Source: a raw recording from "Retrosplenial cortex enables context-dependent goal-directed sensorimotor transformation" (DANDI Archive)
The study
Thirsty head-fixed mice lick for water within 1 s of a 3 ms whisker deflection, rewarded only in one of two background noises (alternating every 20 trials); licking after a 10 ms tone is always rewarded. The authors ask how context changes cortical activity flow from sensation to movement.

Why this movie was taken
One of many sessions imaging calcium-indicator or calcium-insensitive control mice; not chosen for its content. Widefield view of left dorsal cortex through skull, GCaMP6f in layer 2/3 excitatory neurons (line inferred); single cells unresolved. One dF/F panel, brighter meaning more population calcium, but blood volume and movement also alter brightness; no haemodynamic correction. Anterior right, lateral up, midline along bottom. Approximate positions (x from left, y from top, %): whisker S1 (36,42), whisker S2 (34,26), auditory (26,18), tongue/jaw M1 (74,52), whisker M1/M2 (70,81), retrosplenial (43,90). 0-29.85 s, 200 frames, 15 raw frames averaged each (about 0.15 s); each pixel's 25th percentile subtracted; black -1.7%, white +4.0%. Stated pixel 27.8 µm; enlarged 2x. Events: 2.9 s whisker deflection, brown noise (rewarded), first lick ~3.3 s, water; 14.8 s no-stimulus trial, pink noise (whisker unrewarded), no lick response; 25.1 s tone, no lick response. Other movements unlisted.

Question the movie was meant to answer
Does cortical fluorescence change around these events and, if so, where and when?

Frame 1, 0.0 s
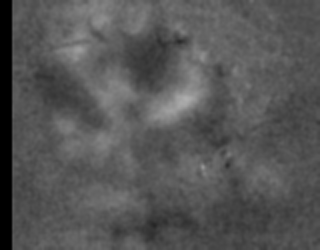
The dorsal cortex of this awake mouse is in uneven spontaneous activity before any listed stimulus. A curved band just anterior to whisker S1, probably in neighbouring body or face somatosensory cortex, is brighter than its own baseline. Cortex lateral to that band, a strip posterior to whisker S1 and parts of retrosplenial cortex are near or below theirs. Whisker S1 is only modestly raised, and tongue/jaw and whisker motor cortex show no strong focus. Small unlisted movements or internal fluctuations could produce this pattern, but one frame cannot separate them from blood-volume change; the fine dark lines and paired spots probably mark vessels.

The signal pools GCaMP6f from many layer 2/3 excitatory neurons, whose calcium rises when they spike, with some contribution from their processes. From other work, a whisker deflection reaches contralateral S1 through brainstem and thalamus, then S2 and whisker motor cortex; licking engages tongue/jaw motor cortex, and reafference from tongue, jaw and body movement spreads activity widely. Background noise tells the mouse whether a deflection pays, so the experiment asks where context gates sensation into licking. A rewarded deflection comes at 2.9 s, so this frame gives a pre-stimulus reference, though not a silent one.

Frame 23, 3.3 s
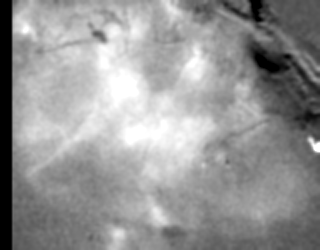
The whisker deflection excites whisker S1 and S2 first, and within 0.4 s much of the left dorsal cortex has risen together. In the frame starting at 3.0 s, about 0.1 s after the deflection, a compact focus appears between whisker S1 and S2, a bigger one-frame jump (1.4%) than any spontaneous one there so far. Probable orofacial and tongue/jaw cortex is low at that moment, but it was already fading at 2.9 s, so the deflection need not have silenced it. Before this, activity moved among short-lived foci in lateral and anterior somatosensory cortex and, at 1.8-2.1 s, in tongue/jaw sensory and motor cortex.

The 3.0 s focus precedes the sharp edge bands that betray tissue motion, so it is probably a true whisker-evoked calcium response. In a related whisker task, deflection likewise lit whisker S1 and S2 first, and calcium-insensitive control mice showed no such response [PMC8285666]. By 3.2 s the bands appear and activity spreads anteromedially, probably into limb or trunk cortex. By 3.3 s, around the first lick, the rise covers most of the cortex, tongue/jaw and whisker motor cortex less strongly. This later, broad part mixes sensory spread, licking, arousal and motion.

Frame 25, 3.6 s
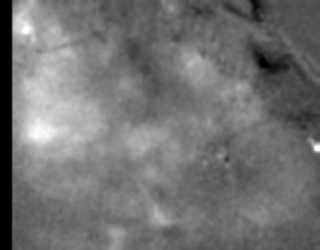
The broad response is already collapsing while activity shifts toward posterior cortex. Most of the loss occurs within about 0.15 s. The focus between whisker S1 and S2 nearly disappears, the limb/trunk patch keeps a weak remnant, and the more anterior, possibly orofacial, focus fades more gradually. Meanwhile cortex posterior to whisker S1, probably visual areas, brightens by 3.5 s and then dims slightly, becoming the strongest broad region. No visual stimulus is listed, so movement- or arousal-related input is a plausible guess. Tongue/jaw motor cortex rose and fell with the rest but gains no focus of its own even after licking began.

A brief sensory volley followed by inhibition could end spiking, and GFP-based GCaMP6f decays over roughly this timescale. However, the sharp lines near vessels and the edge bands weaken along with the drop, so tissue movement probably inflated the 3.3 s peak. Calcium-insensitive GFP mice doing this task also brighten broadly around licking, with vessels outlined, so part of such a rise need not be calcium. The posterior rise, opposite in sign to the general fall, is harder to explain by one uniform brightness change.

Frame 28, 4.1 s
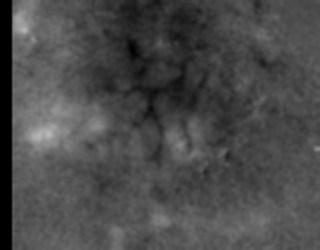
Blood supply is probably now catching up with the recent activity. Lateral somatosensory cortex, around S2 and anterior to whisker S1, darkens steadily, and a branching dark tree sharpens within it by 4.1 s, about 1.2 s after the deflection. In other work, active neurons and astrocytes make pial arterioles dilate within roughly a second, and the extra haemoglobin absorbs light. The tree's vessel-like form and gradual growth fit this better than inhibition, while the anterolateral edge bands fade, arguing against movement as the main cause. Two calcium-insensitive GFP mice in the same task develop a very similar branching dark tree over orofacial cortex after licking, so this darkness needs no change in calcium. Low brightness here therefore does not mean that neurons are silent.

A new focus, probably in limb cortex anteromedial to whisker S1, peaks at 3.9 s and weakens by 4.1 s as dark vessels cross it. Limb movement or touch during licking could drive it. Posterior, probably visual, cortex dims slowly but remains raised; tongue/jaw motor cortex still shows no focus.

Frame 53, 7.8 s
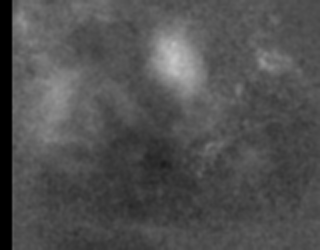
The blood-volume response has run its course, and a new local activation has followed. Darkening is deepest at 5.0-5.1 s, about 2.1 s after the deflection and 1.7 s after the first lick, and is strongest over orofacial and tongue/jaw sensory cortex, reaching tongue/jaw motor cortex and whisker S1. That territory suggests the vessels are answering licking at least as much as the whisker; in GFP mice the post-lick trough falls over the same cortex. Posterior, probably visual, cortex darkens from 4.7 s and stays dark until about 6.5 s, while anterior cortex has recovered by 5.6 s. Because posterior cortex also brightened later, each region's vessels probably dilated in response to its own earlier activity, although dilation spreading between regions could add to the delay. Tongue/jaw sensory cortex dims again, more weakly, near 6.6-6.8 s.

After a brief flicker at 7.2 s, a compact focus strengthens from 7.5 to 7.8 s anterior to whisker S2, probably in mouth or nose somatosensory cortex, and posterior cortex brightens moderately. The smooth focus does not follow vessels, which favours neuronal calcium over a blood-volume undershoot. With no listed event here, unlisted licking, chewing or facial movement is a reasonable guess. Tongue/jaw motor cortex still shows no matching focus, and medial limb/trunk cortex dims.

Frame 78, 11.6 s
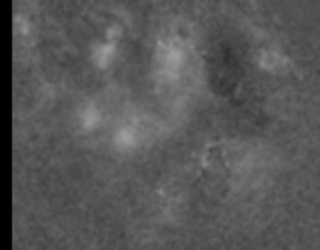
A second brain-wide event arises without a listed stimulus. The mouth/nose focus first peaks at 8.0 s, reaching tongue/jaw sensory cortex, then reverses to local darkening at 8.4-8.6 s. The dark lifts and returns weakly at 9.0 s. Dilation begun when the focus first grew at 7.5 s, together with ending calcium, could explain so quick a reversal. Meanwhile whisker S1 brightens briefly at 8.6 s and cortex lateral to tongue/jaw motor cortex at 8.7-9.0 s.

By 9.6-9.8 s most of dorsal cortex rises, strongest in a strip from whisker S1 toward the midline, with frontal cortex also raised. Spontaneous movement and arousal could drive this, but sharp edge bands reappear, so tissue motion probably inflates it. Posterior and tongue/jaw foci outlast it at 10.1 s.

The rise is gone by 10.4 s. Posterolateral and anterolateral cortex are darkest at 10.8 s, about 1.1 s after its peak, as arteriolar dilation would produce. These are not the regions brightest at 9.6 s, so motion or continuing calcium probably distorts the match. A sharp mouth/nose flare follows at 11.4 s, with spots bordering whisker S1, near S2/auditory cortex and just anterior to tongue/jaw motor cortex, all fading by 11.6 s. Facial movement would link these sensory and motor sites, but none is listed.

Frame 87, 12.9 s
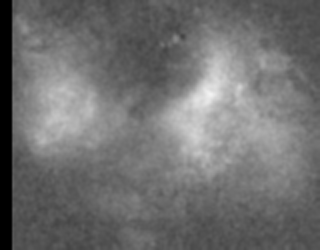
Frontal and face cortex switch on together, without a listed stimulus, and activity then redistributes. Frontal cortex just anterior to tongue/jaw motor cortex stays lit from the preceding mouth/nose flare and climbs from 11.7 to 12.0 s, while the anterolateral patch is at first still dark. By 12.0 s a band extends from there into probable orofacial somatosensory cortex, and whisker S1 has a brief focus. An intense focus beside tongue/jaw sensory cortex flares within about 0.15 s at 12.4 s, fades, and gives way by 12.9 s to an oblique band reaching medially and posteriorly, probably into limb cortex. Unlisted mouth movement followed by limb movement would fit, with motor and reafferent activity mixed.

Posterior, probably visual, cortex is dark until 12.3 s, then rises to a broad patch by 12.9 s. This late rise resembles the one at 3.6 s, so that pattern does not need a whisker deflection; movement or arousal remains a plausible driver. Smooth, regionally staggered foci without strong edge bands favour calcium over tissue motion, though lifting blood-volume darkening may add to the posterior rise.

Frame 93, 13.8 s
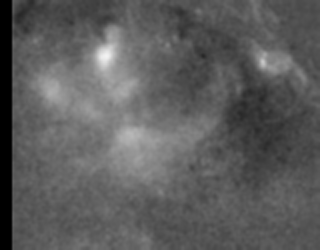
Activity leaves the oblique, probably limb, band and moves through lateral and medial somatosensory cortex, again without a listed stimulus. The band narrows at 13.1 s and has nearly gone by 13.2 s. Probable mouth/nose cortex flares at 13.3 s, spreads anteriorly by 13.5 s, then fades. A compact focus near S2/auditory cortex builds from 13.5 to 13.8 s, while cortex just medial to whisker S1 joins a weaker arc reaching anteriorly. Unlisted face and body movements would fit. Sound is possible laterally because the background noise changes somewhere between 2.9 and 14.8 s, but the switch time is unlisted and a similar focus occurred at 11.6 s.

Frontal cortex around and lateral to tongue/jaw motor cortex darkens from 13.3 s, deepening smoothly by 13.8 s. Coming over a second after its activation began, this fits arteriolar dilation, though inhibition could contribute. The anterolateral bright spot is ambiguous: sharp edge lines sharpen with it, suggesting some tissue motion. Posterior cortex shrinks to a lateral focus.

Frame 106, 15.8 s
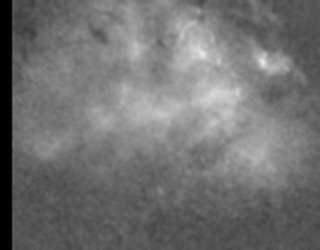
Dorsal cortex sinks into a blood-volume trough, then rises broadly with no stimulus delivered. Tongue/jaw sensory and motor cortex are darkest at 14.1 s, about 1.2 s after the 12.9 s band, as arteriolar dilation would produce. Whisker S1 and probable limb cortex follow at 14.4-14.6 s, only about 0.6 s after their own activity, so fading calcium, inhibition or spreading dilation must contribute there. The S2/auditory focus collapses by 14.3 s, while foci in posterolateral and probable orofacial cortex persist through the trough, suggesting continuing local spiking.

Recovery begins by 14.6 s, before the no-stimulus trial starts at 14.8 s, and by 15.2 s the darkness has lifted almost everywhere, which could be mostly vascular. By 15.5 s orofacial cortex, a patch just anterior to whisker S1 and frontal cortex medial to tongue/jaw motor cortex brighten; by 15.8 s the first two join in a band while medial posterior cortex dims. These smooth, shifting foci favour calcium, probably driven by unlisted movement or arousal. This rise needs no whisker deflection or lick response, so breadth alone cannot mark the 3.3 s rise as whisker-evoked. It is, however, about half as large, and it climbs gradually without the early S1/S2 focus seen at 3.0 s.

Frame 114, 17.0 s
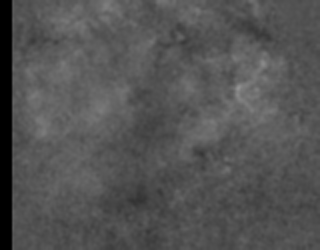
Activity condenses from the broad rise into discrete foci that resemble a whisker-touch map, although no stimulus was delivered. Orofacial and medial frontal cortex are already fading at 15.9 s. By 16.2 s a strong, two-lobed focus has appeared at the S2/auditory border, with weaker foci in whisker S1 and just medial to it. Self-generated whisker movement or contact could drive S1 and S2 together, and sound could contribute laterally, but neither is listed. The smooth spots are centred on known sensory areas, which favours local spiking. The anterolateral edge focus peaks at the same time, so some tissue motion remains possible.

The S2/auditory focus is nearly gone by 16.5 s, while a whisker S1 strip and a patch anterior to it outlast it. Weak activity then passes through orofacial cortex at 16.8 s. By 17.0 s most foci have gone, and cortex anteromedial to whisker S1 is dark. This darkening follows its 15.5-15.9 s activation by about a second, again fitting arteriolar dilation, though calcium decay and inhibition may add to it. Posterior cortex stays mildly raised.

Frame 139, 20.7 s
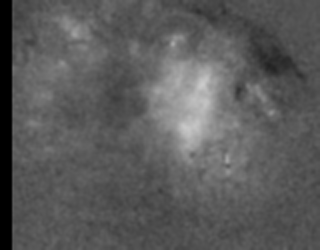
Orofacial cortex fires three bouts in close succession, with no listed stimulus. At 17.4 s a probable mouth/nose focus and a smaller whisker S1 spot flare while posterior cortex is dark. Activity then passes through S1/S2 at 17.7 s and probable limb cortex at 17.9 s, fading by 18.2 s, before posterior cortex brightens at 18.6 s. A second mouth/nose focus grows from 18.8 s, peaks near 3.8% at 19.2-19.4 s and spreads over tongue/jaw sensory cortex. A third, equally strong, peaks at 20.4 s, about 1.1 s later. Both come with a smaller frontal spot just anterior to tongue/jaw motor cortex, so they may pair motor output with facial feedback. By 20.7 s activity has withdrawn into tongue/jaw sensory and probable limb cortex. Unlisted chewing or grooming-like movement would fit.

S2 and orofacial cortex are dark at 18.5-18.6 s, about 1.1 s after the first bout, again fitting arteriolar dilation. Mouth/nose cortex also dips at 20.0 s, 0.6-0.8 s after the second peak but just over a second after that bout began; dilation, ending calcium and inhibition may all contribute before the third bout interrupts it. The darkening anterolateral edge and sharp nearby lines suggest some tissue motion, but such smooth, fast foci are absent in calcium-insensitive GFP mice, which favours calcium.

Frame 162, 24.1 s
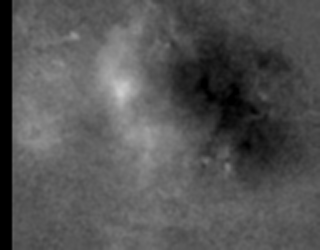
Tongue/jaw sensory, motor and orofacial cortex enter two strong bouts about a second apart, with no stimulus or lick listed. The 20.7 s patch thins while posterior and medial parietal or retrosplenial cortex brighten at 21.3 s and tongue/jaw and limb cortex at 21.5 s. From 22.1 s, peaking at 22.4-22.5 s, a mouth/nose focus is paired with activity in and anterior to tongue/jaw motor cortex. Motor activity has faded by 22.9 s. A second bout then ignites at 23.1 s beside tongue/jaw sensory cortex, dips, and returns at 23.4-23.6 s over sensory and motor tongue/jaw cortex together. Unlisted mouth movement could supply motor output and facial feedback.

Mouth/nose cortex is dark at 21.0-21.6 s and again from 23.6 s, and posterior cortex at 22.5 s, each about a second after its own activity, as arteriolar dilation would produce. The tongue/jaw region falls quickly after 23.6 s and shows deep, branching darkness by 24.1 s. That is 1.0 s after the second bout began and 1.6-1.8 s after the first peaked, so dilation from both fits, with calcium decay or inhibition speeding the initial fall.

Activity now centres on the whisker S1/S2 border (about 2.5%), perhaps from self-generated whisking.

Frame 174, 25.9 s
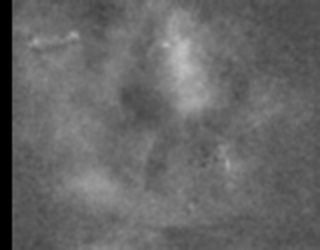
The tone arrives while tongue/jaw and orofacial cortex are still in a deep blood-volume trough. The darkness is greatest at 24.6-24.8 s, 1.0-1.7 s after the 23.1-23.6 s bout, and begins to lift by 25.1 s, around tone onset. Its branching start and smooth recovery resemble the troughs that GFP mice show after licking, so arteriolar dilation is the likely main cause. It reaches the display floor, as the 5.0 s trough did, so their depths cannot be ranked. Weak spiking here could be hidden, so the dark motor cortex does not by itself explain the missing lick.

The S1/S2 focus has faded by 24.8 s. Around the 25.1 s tone, auditory cortex rises only gently, from about 0.3 to 1.0%, and forms no discrete focus; the clearer rise is anterior to S2, beside the recovering trough. Much of dorsal cortex has risen slightly by 25.5 s. At 25.6 s, foci mark the border of S2 and whisker S1 and probable limb cortex; by 25.9 s, an orofacial strip and a medial posterior patch replace them. Auditory input may contribute, and its timing allows it, but similar foci arose without listed stimuli. Movement, arousal and vascular recovery are equally plausible.

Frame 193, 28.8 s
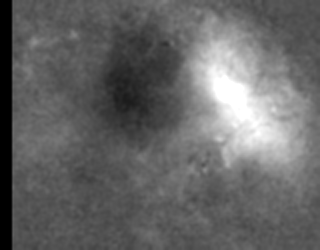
Orofacial and tongue/jaw cortex fire a chain of bouts, ending in an intense motor one. About a second after the tone, at 26.1-26.3 s, an orofacial focus reaching tongue/jaw sensory cortex hits the display limit, then fades by 26.7 s. No lick response is listed, so it could be late tone-related activity, mouth movement or neither; vascular recovery may add to it. A second bout at 27.0-27.2 s runs from tongue/jaw sensory toward probable limb cortex, while whisker S1 and posterior cortex darken. A third at 27.3-27.5 s sits nearer S2, and by 27.6 s activity has moved medially into motor and limb cortex.

By 27.9 s orofacial cortex is deeply dark and posterior cortex has recovered. The trough follows the 26.3 s peak by about 1.6 s, fitting arteriolar dilation, but it also comes only 0.5 s after the third bout, so ending calcium and perhaps inhibition deepen the drop.

Cortex lateral to tongue/jaw motor cortex then rises by 28.4 s, dips, and reaches the display limit at 28.8 s. This smooth, sudden signal is mainly calcium, probably from unlisted mouth movement, and 3.7 s is too late for a direct response to the tone. Whisker S1/S2 remain dark, which could hide weak spiking and sharpens the burst's posterior border.

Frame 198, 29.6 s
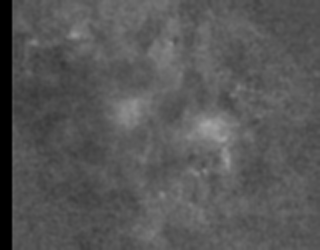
The motor and orofacial burst ends, and activity passes back into somatosensory cortex. The burst peaks at 28.9 s, when a compact focus is already visible just medial to whisker S1, and shrinks from 29.1 s. By 29.3 s an arc links S2, whisker S1 and probable limb cortex to the still-active tongue/jaw region. Most of this collapses within about 0.15 s, leaving small foci in whisker S1 and probable forelimb cortex at 29.6 s. Movement spreading from mouth to whiskers and limb, with its sensory feedback, would fit but is unlisted. The whisker S1/S2 trough has lifted, so vascular recovery may help reveal these foci.

Ending spikes and GCaMP6f decay could account for the fall. At 29.6 s, about 0.6 s after the peak, the burst region has returned close to its baseline without a clear dark patch, which is still early for arteriolar dilation.

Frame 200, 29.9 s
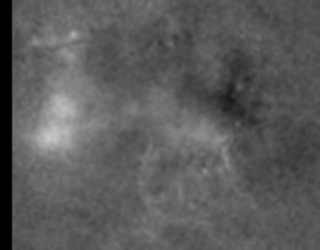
Activity jumps to posterior, probably visual, cortex as the recent motor and orofacial burst pays its blood-volume cost. At 29.7 s, a strip anterior to S2, probably mouth or nose cortex, flares while the whisker S1 focus fades. The strip is gone by 29.9 s, when two weak posterolateral foci have grown into a strong, two-lobed patch. The lobes could be primary and higher visual areas driven by eye movement, self-motion or arousal, but no visual stimulus or movement is listed. The smooth patch favours calcium, although a sharpening line at the posterolateral edge suggests some tissue motion. Probable forelimb cortex dims gradually.

Cortex lateral and posterior to tongue/jaw motor cortex darkens by 29.7 s and narrows to a branching dark core, 0.8-1.0 s after the 28.9 s peak, as arteriolar dilation would produce. Its abrupt onset also allows for calcium decay, inhibition or motion.

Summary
Dorsal cortex in this mouse was never quiet. Layer 2/3 populations fired in short bouts, often lasting a few tenths of a second, that moved among probable orofacial, whisker, limb, motor and posterior territories, mostly without a listed event. After the rewarded whisker deflection (2.9 s), a focus appeared between whisker S1 and S2 at 3.0 s; much of the cortex rose by 3.3 s, around the first lick, then collapsed by 3.6 s as posterior cortex brightened. Weaker broad rises came at 9.6 s without a stimulus, at 15.2-15.8 s in the no-stimulus trial and around 25.5 s after the tone. Orofacial or tongue/jaw cortex had strong bouts at 19.2-19.4, 20.4, 23.1-23.6, 26.1-26.3 and 28.8-29.1 s, with no listed lick.

Several bouts were followed about 1-1.7 s later by local darkening, sometimes branching (deepest near 5.0, 10.8, 14.1 and 24.7 s). Active cortex probably dilated its arterioles, adding light-absorbing haemoglobin. GFP control mice, whose signal does not report calcium, show the same branching darkness after licking, but no compact fast foci. The recording therefore mixes calcium foci with delayed blood volume, plus tissue motion at some moments (3.2-3.6, 9.6 s). The movie ends with a posterior, probably visual, patch at 29.9 s.

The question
The movie answers it partly. After the deflection, fluorescence rises first at the whisker S1/S2 border (3.0 s, before motion bands), then in probable limb cortex (3.2 s), broadly (3.3 s) and in posterior cortex (3.5-3.6 s). The first step is probably sensory: related work finds the same early S1/S2 response and none in calcium-insensitive mice [PMC8285666]. The later, broad part overlaps licking and motion. The no-stimulus trial shows a gradual rise about half as large, starting from a trough already lifting before 14.8 s. The tone brings only a gentle auditory rise with no clear focus, then an orofacial bout a second later. The 9.6, 12.0-13.8 and 17.4 s bouts needed no listed stimulus, so one trial each cannot prove cause. With one whisker trial, context cannot be tested; that needs many aligned trials.

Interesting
1. Darkening trails local activity by about 1-1.7 s, clearest after 3.3 and 23.1-23.6 s. This probably reports neurovascular coupling; I am confident for the branching troughs, which GFP mice share, less so for falls within 0.6 s of a bout, where calcium decay or inhibition must help. Simultaneous haemoglobin-sensitive reflectance imaging would separate them.

2. Tongue/jaw motor cortex rose only diffusely around the listed lick, with no clear focus, yet fired intensely at 23.4-23.6 and 28.8-29.1 s. These bouts could be chewing, grooming or attempted licks that missed the spout, or activity without movement. The post-lick trough was nonetheless deepest over orofacial and tongue/jaw sensory cortex, as in licking GFP mice, so motion and blood volume may have masked the lick signal. The contrast is clear, its cause a guess. Face video and jaw-muscle recordings would test it.

3. Posterior, probably visual, cortex sometimes brightened as somatosensory bouts waned or shifted (3.5-3.6, 18.6, 29.9 s). Eye movement, self-motion or arousal could drive it. My confidence is low, because at 12.9 s it rose alongside a somatosensory band and at 17.4 s it was dark during an orofacial flare. Pupil and eye tracking, retinotopic mapping and recording in darkness would test it.

